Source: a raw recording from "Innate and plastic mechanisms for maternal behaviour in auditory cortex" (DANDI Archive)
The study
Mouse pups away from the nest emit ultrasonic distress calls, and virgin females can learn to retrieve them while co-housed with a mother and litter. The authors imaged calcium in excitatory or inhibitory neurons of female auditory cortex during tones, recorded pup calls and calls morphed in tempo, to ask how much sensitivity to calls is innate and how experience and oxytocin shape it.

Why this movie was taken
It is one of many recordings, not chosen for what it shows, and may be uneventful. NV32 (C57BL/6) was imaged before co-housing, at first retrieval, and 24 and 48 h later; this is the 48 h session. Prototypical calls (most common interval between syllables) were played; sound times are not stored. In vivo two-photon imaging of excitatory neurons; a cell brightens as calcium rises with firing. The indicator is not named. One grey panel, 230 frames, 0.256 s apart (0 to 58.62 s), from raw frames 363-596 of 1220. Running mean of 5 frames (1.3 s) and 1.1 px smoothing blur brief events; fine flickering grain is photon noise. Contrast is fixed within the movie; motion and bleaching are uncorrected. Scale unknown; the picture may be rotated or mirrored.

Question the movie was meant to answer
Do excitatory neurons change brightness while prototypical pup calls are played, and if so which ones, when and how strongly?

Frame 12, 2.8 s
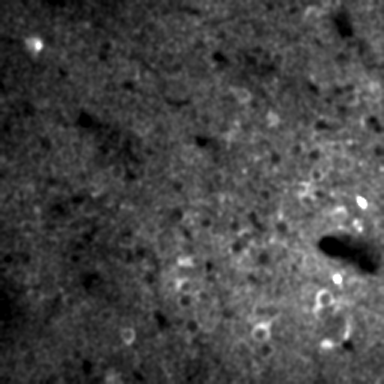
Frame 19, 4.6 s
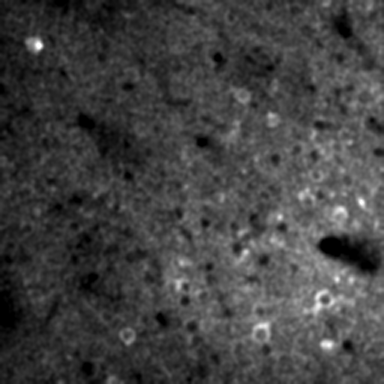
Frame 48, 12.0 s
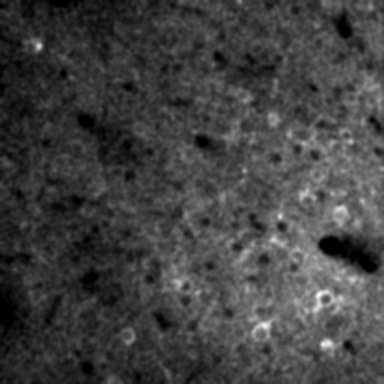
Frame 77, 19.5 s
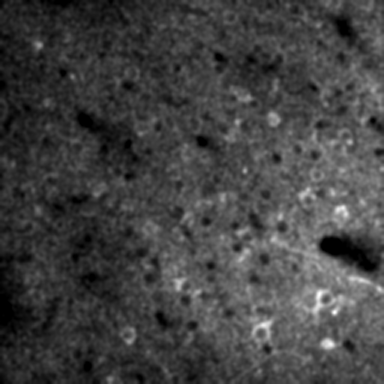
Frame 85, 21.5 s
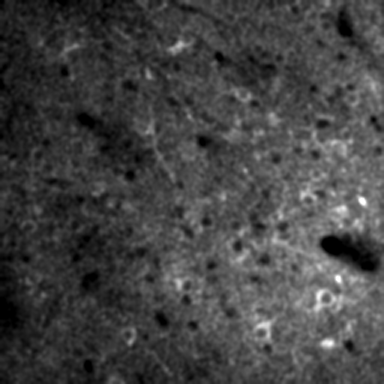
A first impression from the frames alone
Paired spots ignite as the imaging plane moves, then sometimes stay bright after it returns. Seen: in most joint rises, nearby tissue changes with the spots. The small ring above the vessel is faint or broken near 21.5, 32 to 35, 38.4, 46.8 and 55 s, and the soma beside it looks forked near 2.8, 33, 38.4 and 55 s. This qualifies the earlier summary, which said the tissue does not return to a displaced plane in most episodes. At 23.3 to 23.8 and 48.4 s the small ring is clear again while both spots are still bright. A plane shift alone should end when the plane returns; calcium clearance would outlast it. Inference: firing or dendritic spikes may start with animal movement or arousal, with some refocusing added. A call-evoked startle could cause both.

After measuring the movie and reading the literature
Paired dendrite flashes, mostly without focus shift
Two bright spots beside a blood vessel flash together, probably as parts of one active neuron, and in five of seven flashes the surrounding tissue looks as it does at rest, so a shift of focus is unlikely to be the main cause.

What cannot be tested comes first: without a z-stack, inert label, sound times or body tracking, neither axial displacement nor a call-evoked startle can be measured here, and single-neuron identity is inferred.

The paired spots are real. They lie 82 px apart, correlate at 0.91-0.93 and rise together seven times, five strongly and twice as small re-rises. In all five strong events a third spot and a thin process brighten too. The correlation exceeds the largest that independent time-shifting of this movie's units gives (0.86 at 95%).

The ring and fork evidence fails. The ring is equally strong with spots on or off, and at the 'faint' and 'clear' times; neither it nor the fork stands outside the 5-95% range of control patches. The listed returns at 23.3-23.8 and 48.4 s show nothing, because the tissue had barely left its resting pattern in those episodes.

The broader tissue test is mixed. In five of seven rises, texture at the peak is within 1.1 sd of rest; in two, 6.7 and 33.3 s, it is not. Against my reading, held-out texture follows the spots above null, spots-on frames are disturbed more often than off frames (32% against 4%, or 14% against 2% without lateral terms), and texture components account for about half of spot variance. One event, 32-36 s, supports the reader's idea: texture nears rest while the spots are still 0.63-0.82 of maximum. That is one of seven, and regression leaves no remainder at 33.5 s.

Movement is loosely linked. Onset speed is above null overall, but three onsets are above the 90th percentile and three below the median; dropping the 32 s event removes significance, and two of ten motion peaks precede a large rise. Pooled onsets show the bias in three of five other movies.

Could processing produce this? The five-frame mean and smoothing cannot create synchrony between spots 82 px apart, but they lengthen decays, blur onset order to about 1.3 s, and make noise look like changing rings. Saturation clips some peaks. Imaging one plane permits refocusing. The clip is 234 of 1220 raw frames, so seven events are a small sample.

I commit, at about 75%, to ordinary calcium events in processes perhaps of one neuron, with some refocusing possible at 32-36 s. Nearest opened work, in V1, reports sibling branches at r 0.92; twitch-related activity in auditory cortex and axial artefacts are also published. Nothing of principle is left as new. The source article was unreadable.

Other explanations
1. Refocusing alone (about 10%). For: texture coupling; at 31.7 s texture was already -3.7 sd with spots only 0.30 of maximum. Against: 4 of 5 large peaks near rest texture; 8 of 10 motion peaks without a large rise.
2. Calcium plus appreciable refocusing in the 32-36 s event (about 45%; overlaps the best explanation). For: texture change and no residual at 33.5 s. Against: spots remain at 0.82-0.85 while texture recovers. One event only.
3. Texture change is weak tissue activity rather than displacement: cannot be separated. The on-off map is slightly positively skewed (0.11).
4. Movement or arousal drives the neuron (about 25%); call-evoked startle is a sub-case (about 5%). For: onset speed above null overall, also for 39 onsets of 10 non-paired units here. Against: 3 of 7 spot onsets below median speed; result depends on one event.
5. Two or more coupled neurons instead of one: not excluded. r 0.93 exceeds the shuffled maximum of 0.86 but does not identify a cell.
6. Ring/fork changes are noise (about 90%): a check.

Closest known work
Nearest: PMC6974354 (passages opened). Apical tuft branches of single layer 5 neurons in awake mouse V1 have calcium correlated at r 0.92, mostly global events. Same: distant processes at r 0.91-0.93. Differs: V1, sparse labelling, reconstruction, tdTomato motion control. Left as new: nothing of principle; only an unverified example in auditory cortex during pup calls.
PMC13326863 (passages opened): spontaneous and sound-evoked whisking twitches are represented by some layer 2/3 excitatory neurons of mouse auditory cortex. Same: region and movement. Differs: movement and sounds recorded, no pup calls.
PMC7318612 (passages opened): axial shifts of microns cause false fluctuations in small structures. Same: the artefact in question. Differs: z-volume and vessel marker.
PMC10499203 (abstract only): locomotion and sound coding in auditory cortex.

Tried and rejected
A first, less constrained ring filter gave mixed values; repeated with lateral terms and 300 controls, no ring effect. Search for spots-off frames in the same plane as spots-on frames was uninformative. A regular 6 s motion rhythm did not hold. My earlier statement that only 32-36 s disturbs texture is corrected: 6.7 s does too, at -2.5 sd. My first counts of synchronous pairs in other movies (4 of 5) lacked a null; with one it is 3 of 5. Texture correlation fell during large movements in 990 and 874, so the measure sees disturbance, but this is not a calibrated axial control.

